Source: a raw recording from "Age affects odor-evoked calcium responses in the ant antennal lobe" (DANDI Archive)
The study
The authors image odour-evoked calcium signals in the antennal lobe of living clonal raider ants (Ooceraea biroi), about two weeks old (nurse-like) or two months old (forager-like), and ask whether odour coding differs with age. Ants receive five general odorants or two alarm pheromones, at 3% or 48% in paraffin oil, or the solvent.

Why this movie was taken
It is one of many recordings, not chosen for what it shows. A 60-day-old worker (clonal line B) is given 48% 3-hexanone, a general odorant, triggered from 2.4 to 7.4 s; arrival time at the antenna is not stated. GCaMP6s in Orco-positive olfactory sensory neurons reports calcium in their axons in the glomeruli. Right antennal lobe, two-photon; up is lateral, right is anterior, but the picture may be rotated or mirrored. Top row: mean of 4 planes 25-70 µm deep; bottom: 4 planes 85-130 µm deep. Left: fluorescence, contrast set separately for each row; right: dF/F against the first 3 volumes (dark grey no change, brighter a rise, black a fall). 40 volumes, 1.21 s apart, 0-47.18 s; 0.385 µm per pixel. Only 8 of 33 planes are used, so some glomeruli are missed. Planes are aligned in x and y only: depth motion can cause flicker or mottling, and bleaching slow dimming.

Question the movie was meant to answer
Does calcium in the sensory axons change around the odour stimulus in this older ant and, if so, where, when and for how long?

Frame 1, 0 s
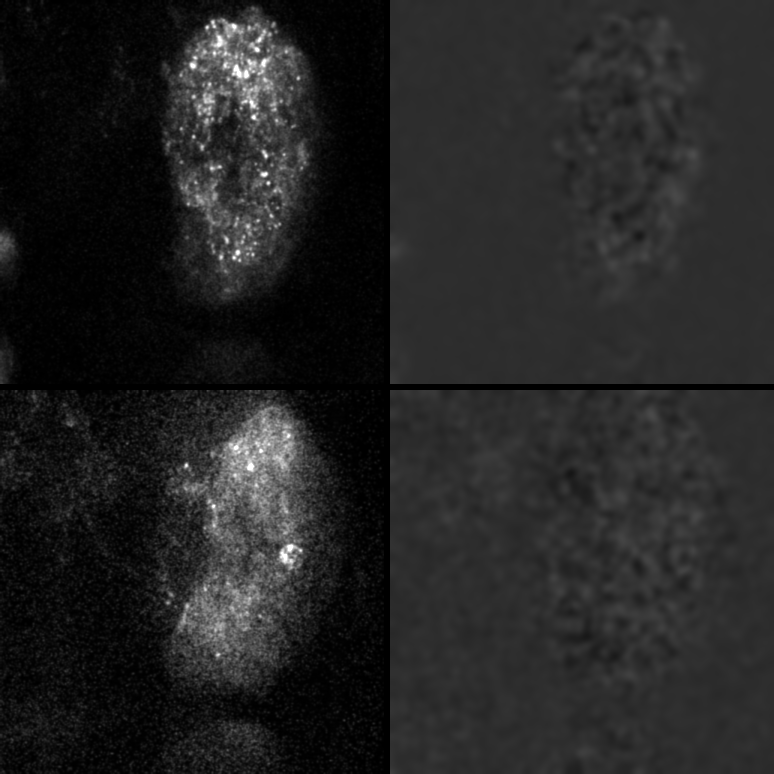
The olfactory sensory neurons of this 60-day-old ant send axons from the antenna into the antenna's first brain relay, the antennal lobe, and GCaMP6s reports calcium in those axons. In insects generally, neurons expressing the same odorant receptor, each paired with the co-receptor Orco, converge on one glomerulus; clonal raider ants have about 500. Odour binding opens the receptor-Orco channel in the antenna, spikes travel down the axon, and calcium entering the terminals drives transmitter release onto projection and local neurons, which are unlabelled here. An odour should therefore appear as calcium rising in particular glomeruli, and the test is whether 3-hexanone does this in a forager-aged worker.

No odour has been triggered yet, and the axons are at rest. Labelled terminals fill an oval lobe, densely speckled in the shallower planes around a darker core, probably with few sensory endings, and more diffuse at depth. One compact cluster of bright spots there may be a glomerulus with high resting calcium or dense reporter, which brightness alone cannot separate. The dF/F map shows only fine mottling, with no glomerulus-sized rise; since this volume belongs to its own baseline, near-zero change is expected and does not exclude spontaneous firing.

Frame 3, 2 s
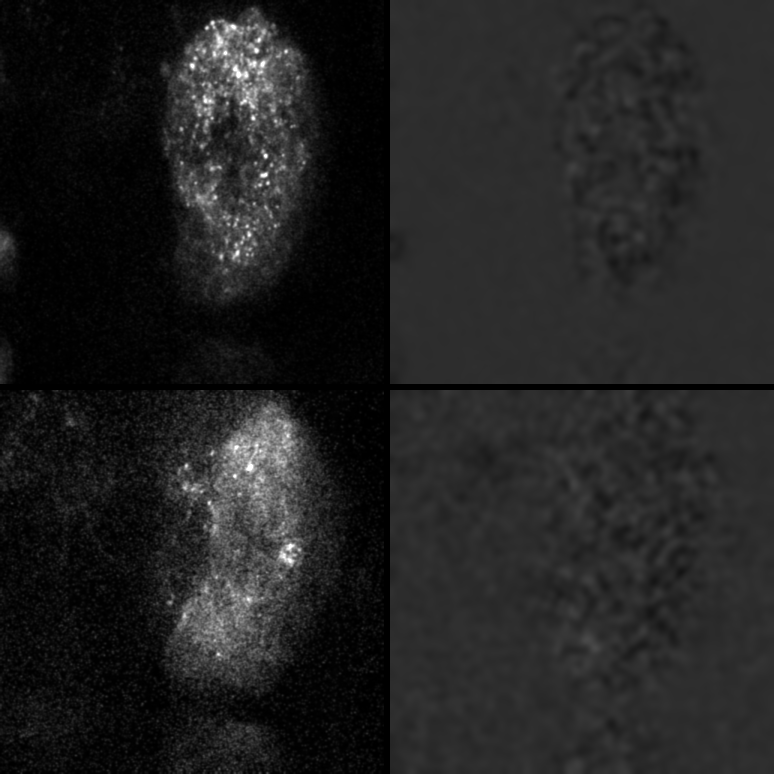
The sensory axons stay at rest through the third and last baseline volume, so the lobe enters the odour period without any detectable glomerular response. The trigger falls at about this moment (2.4 s), but odour must still reach the antenna and open receptor-Orco channels before spikes load the terminals with calcium, so a response is not yet expected.

Terminals keep the same pattern in both depth ranges. The compact deep cluster holds its brightness over all three volumes, which argues against a brief spontaneous burst there and fits stable resting calcium or dense reporter. A faint rise in the medial part of the deep lobe, and slightly lower signal along one side, are no larger than the flicker between volumes and could come from small depth motion. This sets the noise level: a real odour response should fill a glomerulus and last several volumes. Steady tonic firing would be hidden, because it is part of the baseline itself.

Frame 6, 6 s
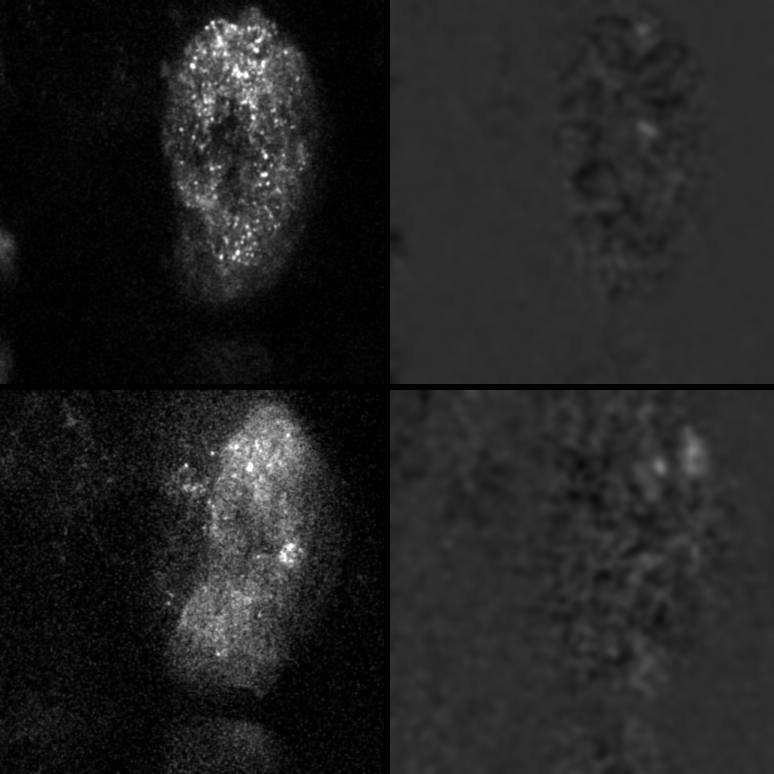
The first glomerulus-scale calcium rises now appear, while the odour is still being delivered. At 6 s, two neighbouring patches brighten in the lateral-anterior part of the deep lobe. They were at most hinted at one volume earlier and now stand above the mottling. In the shallow planes, a smaller spot near the core has stayed in the same place since 4 s, and another has appeared near the lateral tip.

The simplest reading is that 3-hexanone is driving a few Orco-positive neuron types, whose spikes are loading calcium into their terminals. Most of the lobe, including the compact deep cluster, shows no clear rise, as expected if few receptors bind this ketone strongly. The delay of the deep patches could reflect odour arrival, slow neuronal recruitment or GCaMP6s build-up.

Depth motion remains possible, because the deep anatomy changes slightly in this volume and the strongest patch lies at the dim lobe margin. Persistence at the same sites would favour a true odour response.

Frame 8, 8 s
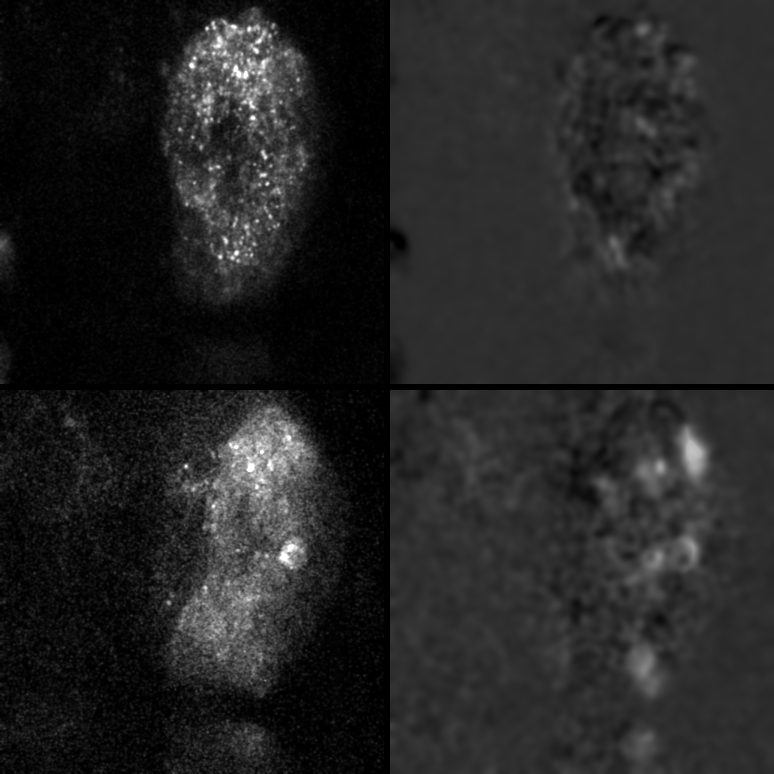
The calcium response builds in the same deep terminals and spreads to more sites, which supports 3-hexanone exciting a limited set of Orco-positive neurons. The lateral-anterior patch climbs from about a third above baseline at 6 s to more than 80% at 8 s, while its neighbour persists and broadens. A patch near the medial end, barely hinted at 6 s, rises steadily. A faint labelled body just medial to the lobe brightens with them, so it may be other antennal-lobe tissue receiving odour input.

The compact cluster gains a bright rim beside another new patch. Its centre also brightens by 8 s, but that gain is small against its high resting fluorescence, so the hollow look need not mean a silent core. Axon endings concentrated in the outer rim, as in hornet glomeruli [PMC5469875], could add to it.

The terminals are still gaining calcium just after the trigger ends at 7.4 s, probably because odour lingers at the antenna and GCaMP6s accumulates signal slowly. Motion is a concern: a dark arc borders the lateral tip, where a small shallow spot has brightened since 6 s. The deep sites are harder to explain by motion alone: another recording of this ant with the same odour lights up closely matching places, whereas an alarm pheromone leaves most of them out.

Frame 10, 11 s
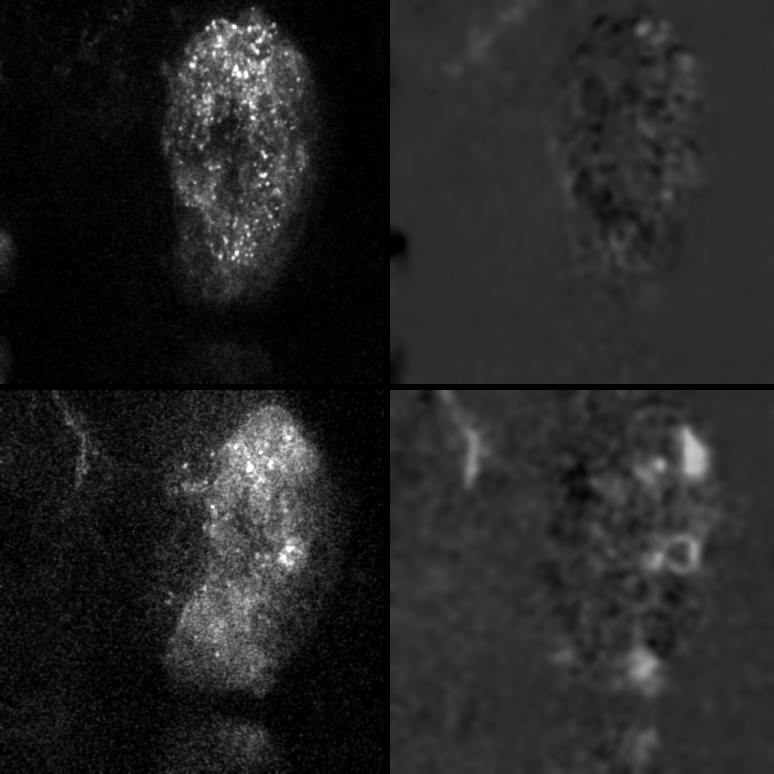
The sensory terminals keep their calcium high almost 4 s after the trigger ends, and the same deep sites stay active, so the response to 3-hexanone is sustained and selective. The lateral-anterior patch has levelled off at about twice its resting signal, whereas the medial patch makes its largest step only at 10 s and then wavers no more than volume-to-volume noise. The medial terminals therefore load calcium slightly later, through weaker drive, later recruitment or slower build-up. The body medial to the lobe stays raised alongside them.

The rim around the compact cluster sharpens, and the cluster itself remains some 10-15% above rest. Rim and core gain similar amounts of fluorescence, so the ring largely reflects how little the rise adds to an already bright core. Its spots rearrange by 11 s, so a small depth shift may also shape the ring.

A thin process posterior to the lobe emerges gradually, with a fainter strand in the shallow planes, while labelled tissue at the posterior edge of the field disappears. The same process is already visible at rest in other recordings of this ant, so tissue sliding into these planes, perhaps an autofluorescent trachea, seems likelier than axonal calcium. In the shallow lobe, a small lateral-tip spot reaches about 30% above baseline and the anterior margin brightens faintly. Both coincide with this shift, so neither is a secure response.

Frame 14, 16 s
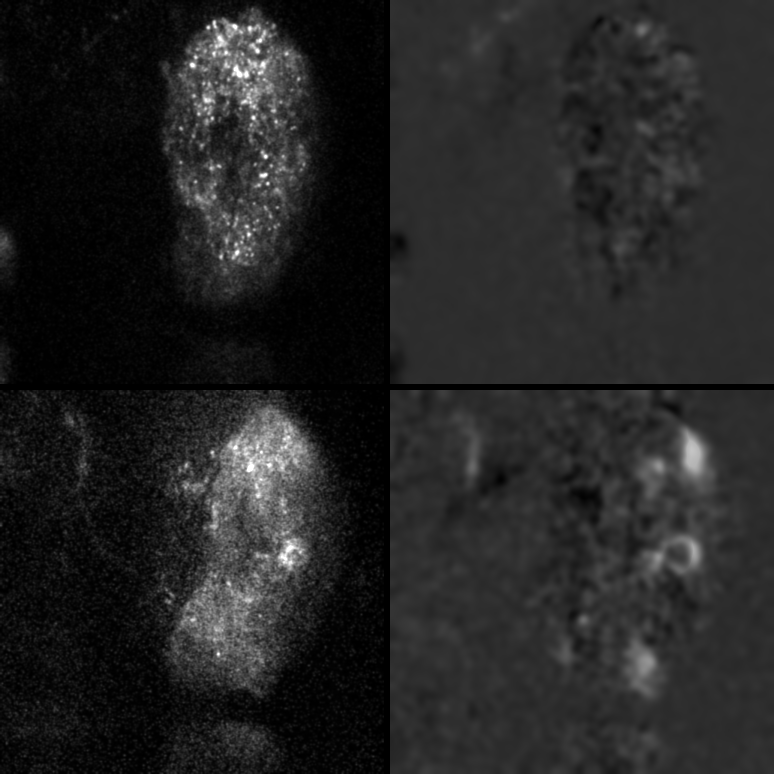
Calcium is falling at different rates in the responding sensory terminals, almost 9 s after the trigger ended. The lateral-anterior patch stays near its maximum through 16 s, narrowing only slightly. The medial patch holds its plateau until about 15 s, then becomes patchier and dimmer, while the neighbour of the lateral-anterior patch and the patch beside the compact cluster fade gradually. GCaMP6s usually decays over a second or a few, so sensor lag alone is unlikely to explain such persistence. Prolonged responses that outlast the odour are also described in fly sensory axons [PMC5960692]. Lingering odour, continued receptor-Orco firing or slow calcium clearance from the terminals probably contributes, and could differ between neuron types.

The posterior process fades well ahead of the strongest patch, so the two do not share one time course; this weakens a single tissue shift as the cause of both. The rim persists, and in fluorescence a round halo now surrounds the bright cluster, which fits a whole glomerulus brightening around a reporter-rich core but also a changed depth. The body medial to the lobe remains raised. In the shallow lobe, the lateral-tip spot and faint anterior margin persist through 16 s, but they are small and share the period of tissue shift, so they remain uncertain.

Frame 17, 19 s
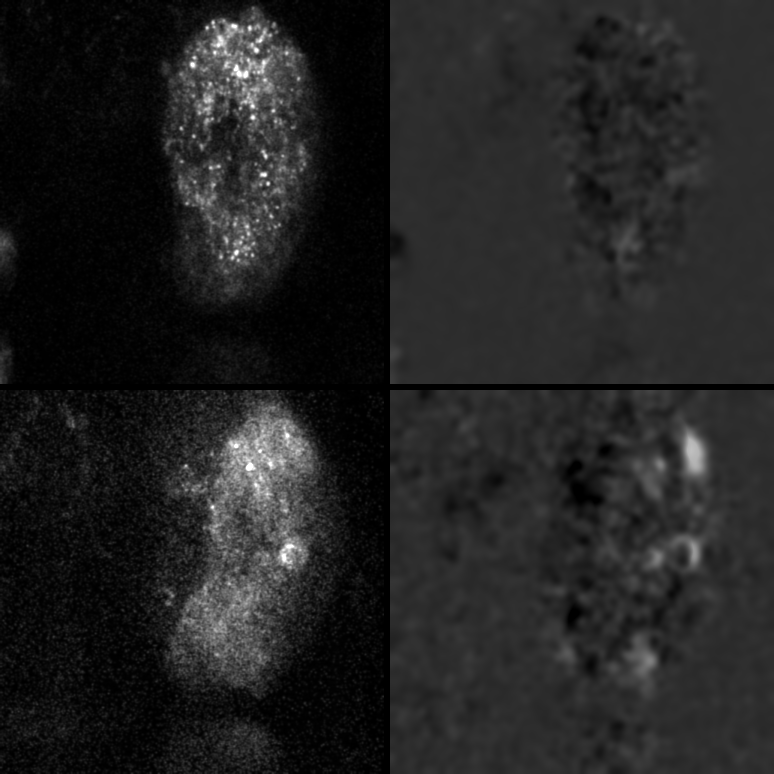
The responding terminals are clearing calcium slowly and unequally, so part of the 3-hexanone response outlasts the trigger by almost 12 s. The lateral-anterior patch narrows but stays strong through 19 s, whereas the medial patch has lost about half of its peak rise and the neighbour of the lateral-anterior patch is weaker and broken. The body medial to the lobe has returned almost to rest. Such different decays at fixed sites fit neuron types that differ in how long they keep firing or in how fast their terminals clear calcium, even if odour lingers at the antenna.

The rim around the compact cluster holds to 18 s, then thins and opens on one side, as its mean signal falls along with the other sites. The core has returned to its resting brightness while the rim is still raised, so the ring is now more than a dilution effect. Longer activity in the outer shell or a small depth shift could cause that.

A posterior area of the deep lobe, slightly below baseline since about 8 s, darkens further from 18 s, and more dark spots follow by 19 s. It also darkens in this ant with an alarm pheromone, so it is not specific to 3-hexanone; motion or bleaching is likelier than suppressed tonic firing, because the shallow lobe also darkens slightly. The shallow lateral-tip spot is fading, and a weak medial spot lingers, too faint to call a response.

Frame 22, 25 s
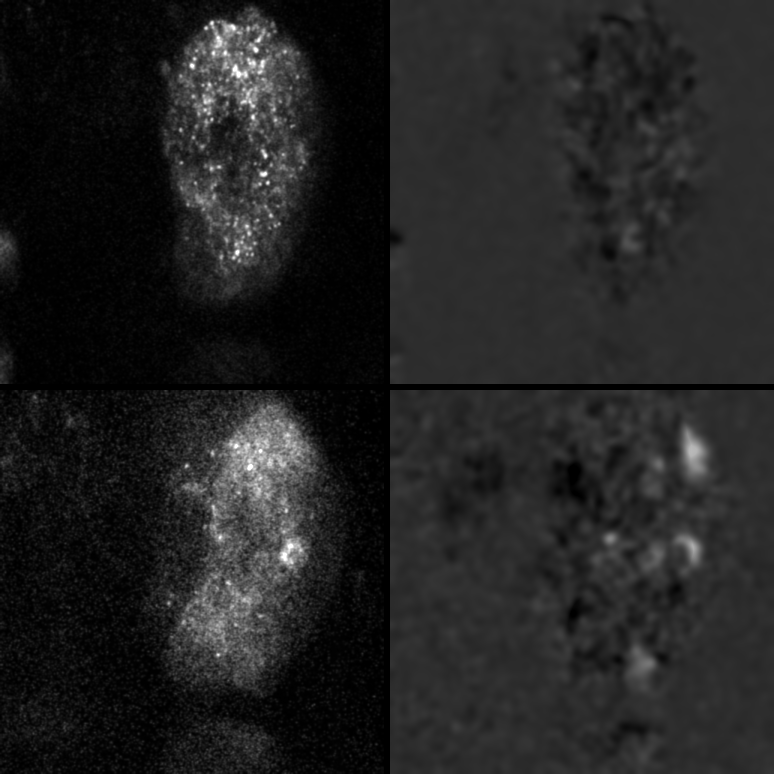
The responding terminals now differ in the course of their decay, nearly 18 s beyond the trigger. The medial patch, which had been fading, holds near 30% above rest as a compact spot. The lateral-anterior patch has had no fast decay at all: it remains strongest and has only crept down since its plateau. The neighbour of the lateral-anterior patch persists faintly. Continued receptor-Orco firing driven by residual ketone, or slow calcium clearance, could sustain these signals. A lasting depth shift could also hold dF/F high, especially at the lobe margin, so the late signal is weaker evidence for activity than the earlier build-up.

The rim around the compact cluster remains as a one-sided crescent. The bright cluster lies toward the posterior side of its halo, so an active glomerulus would show its rise mainly on the other side; a displaced bright structure could look similar. The patch beside it weakens after 23 s.

The posterior dark area lightens by 22-23 s, then deepens again along with tissue outside the lobe, which favours motion over suppressed firing or steady bleaching. A small central spot appears abruptly at 24-25 s, too late and sudden to call an odour response. In the shallow lobe the lateral-tip spot and the anterior margin are back to baseline, and no clear response remains.

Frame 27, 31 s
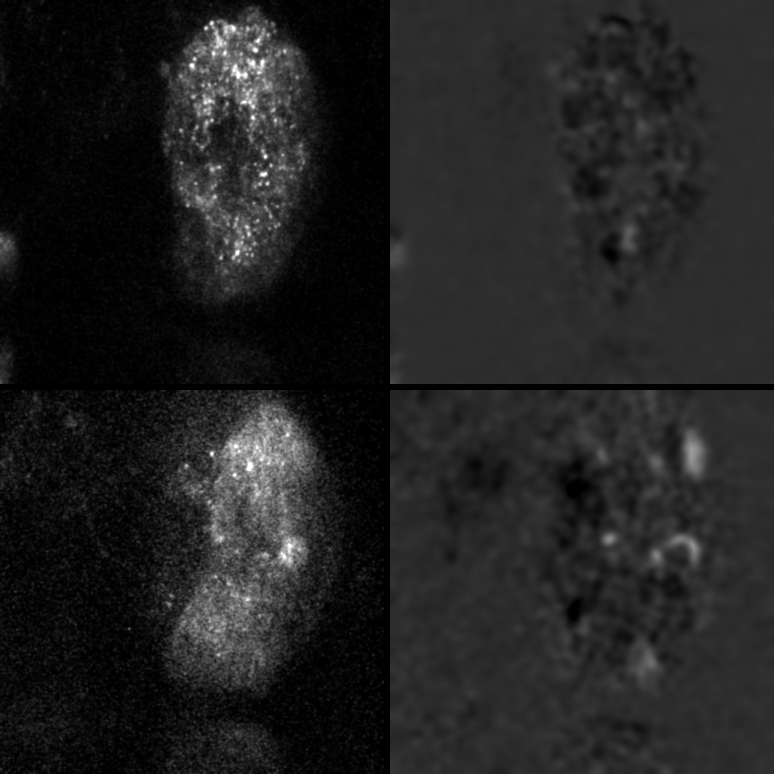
The two main responding groups of terminals are still losing calcium signal, almost 24 s after the trigger ended. The lateral-anterior patch dims and narrows, with its steepest fall so far near 30 s, leaving it about half as far above rest as at its peak. The medial patch holds until 27 s and then becomes fainter. Both stay above baseline at their original sites. Gradual clearance of residual ketone or of terminal calcium would fit this, but a lasting depth offset could supply part of the remaining signal.

The small central spot persists to 31 s. It began so late and so suddenly that displaced tissue seems likelier than a new odour response. The rim now arches toward its posterior neighbour and its mean signal keeps easing slowly, as expected if calcium is clearing from that glomerulus, though its changing outline still points to some motion. In the shallow lobe, the weak medial spot sits against a dark one, a pairing expected from displacement, so no convincing response emerges there.

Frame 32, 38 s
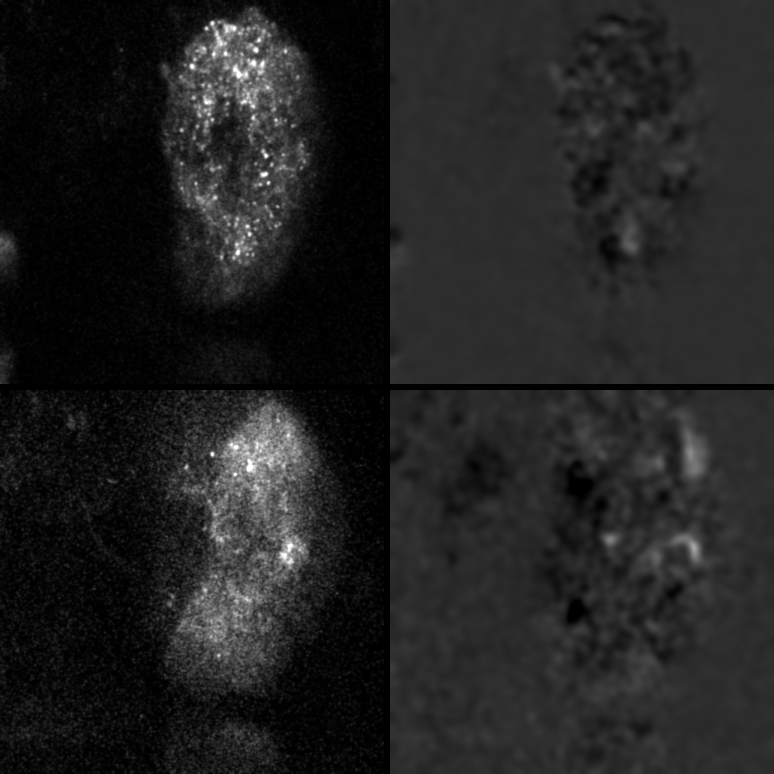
The medial terminals have nearly returned to resting calcium, so their response to 3-hexanone is ending about 30 s after the trigger closed. Their patch is still distinct at 33 s, sinks close to the mottling by 34 s, and leaves only a diffuse trace at 38 s. The central spot and the posterior dark areas barely change over the same interval. That contrast suggests decaying calcium in the medial patch and, at the other sites, a lasting displacement of tissue or reporter.

The lateral-anterior terminals remain above baseline but weaker than at their peak. By 38 s their patch stretches along the lobe margin with a dark sliver beside it, a pairing that motion can produce, so how much of this late signal is calcium is uncertain. The slower decline could still mean prolonged firing or slower calcium clearance in that neuron type. The rim around the compact cluster stays a lopsided arch, and the shallow lobe shows no new response.

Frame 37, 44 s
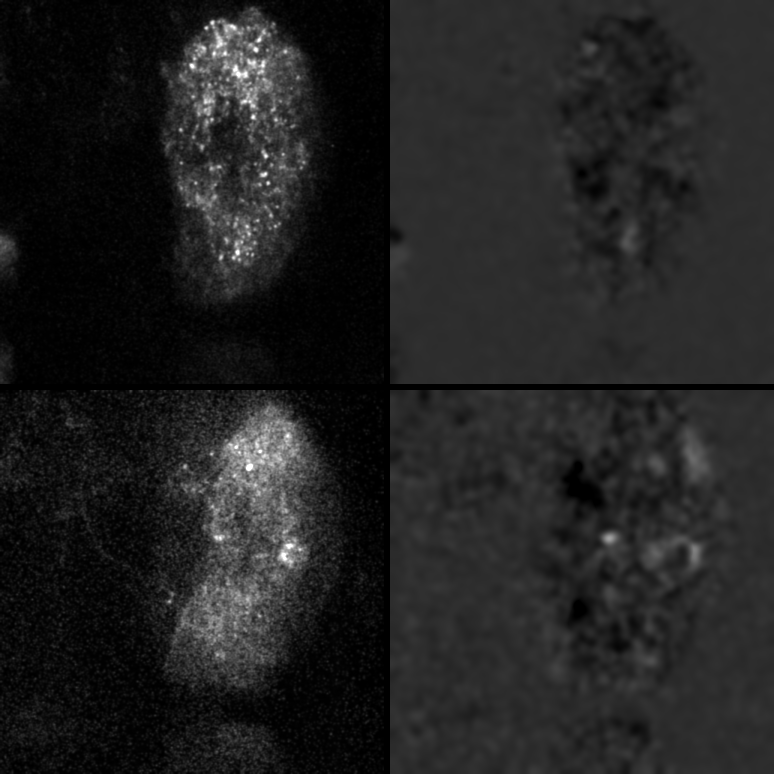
The lateral-anterior terminals remain the strongest of the responders still above rest, and their calcium signal is fading slowly. Their patch changes little to 42 s, then looks dimmer and more diffuse at 44 s, about 36 s after the trigger ended; one volume cannot separate a real step down from flicker. Weaker signal also lingers in their neighbour and in the patch beside the compact cluster. The medial terminals stay near baseline with only faint, shifting traces, so their response is essentially over. This difference still fits longer firing or slower calcium clearance in the lateral-anterior neuron type, though a lasting depth offset could supply part of the remainder.

The central spot strengthens by 44 s, where fluorescence now shows a compact bright point. Reporter-rich axon endings moving into the imaged depth explain this better than an odour response starting so late. The rim around the compact cluster switches between arch and nearly closed ring from one volume to the next, but its mean signal continues a slow, shallow decline. Motion probably alters its outline while some calcium signal remains. The shallow lobe keeps only its weak medial spot.

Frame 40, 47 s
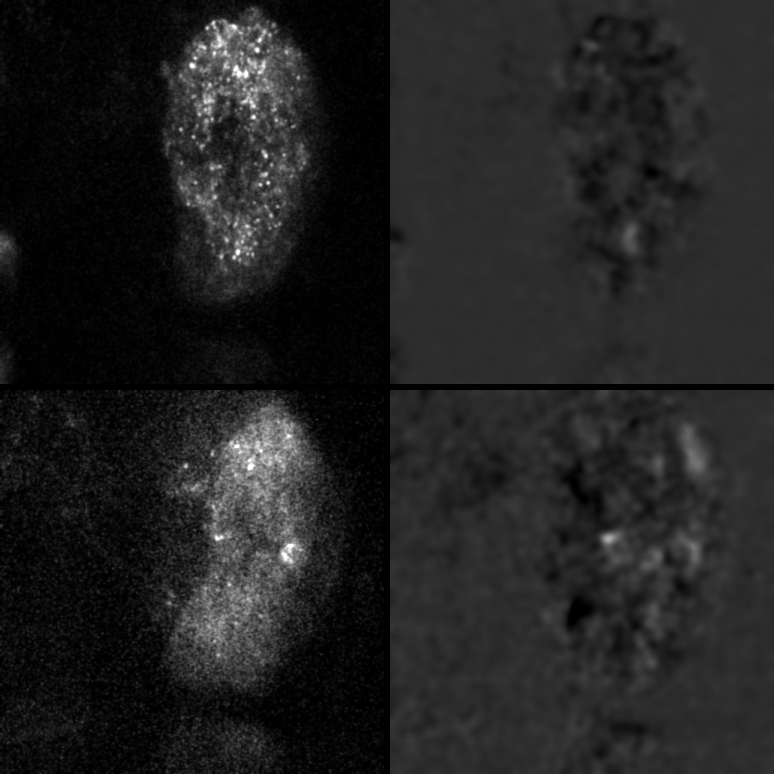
The lateral-anterior terminals still hold a signal about 30% above rest as the recording ends, almost 40 s after the trigger closed. Their patch brightens again at 45 s and remains at 47 s, so the dip at 44 s was flicker rather than a step down in calcium. Prolonged firing, slow clearance or a depth offset remain possible. The medial terminals show only shifting traces and have essentially recovered.

The rim around the compact cluster is uneven but weaker, and its mean signal has followed the odour sites up and slowly down, so part of it is probably calcium in that glomerulus. The central spot persists and gains a faint halo, one posterior dark area shrinks while the other persists, and neither follows the odour's time course, so tissue displacement probably dominates there.

Overall, 3-hexanone most likely excited a few Orco-positive neuron types in this older ant: calcium rose from about 6 s, stayed near its maximum from 8 to 15 s and decayed unequally, with only small, uncertain changes in the shallow planes. A second recording of this ant with the same odour shows matching main sites and the same order of recovery. Neither includes solvent or a younger ant, so they cannot show an effect of age.

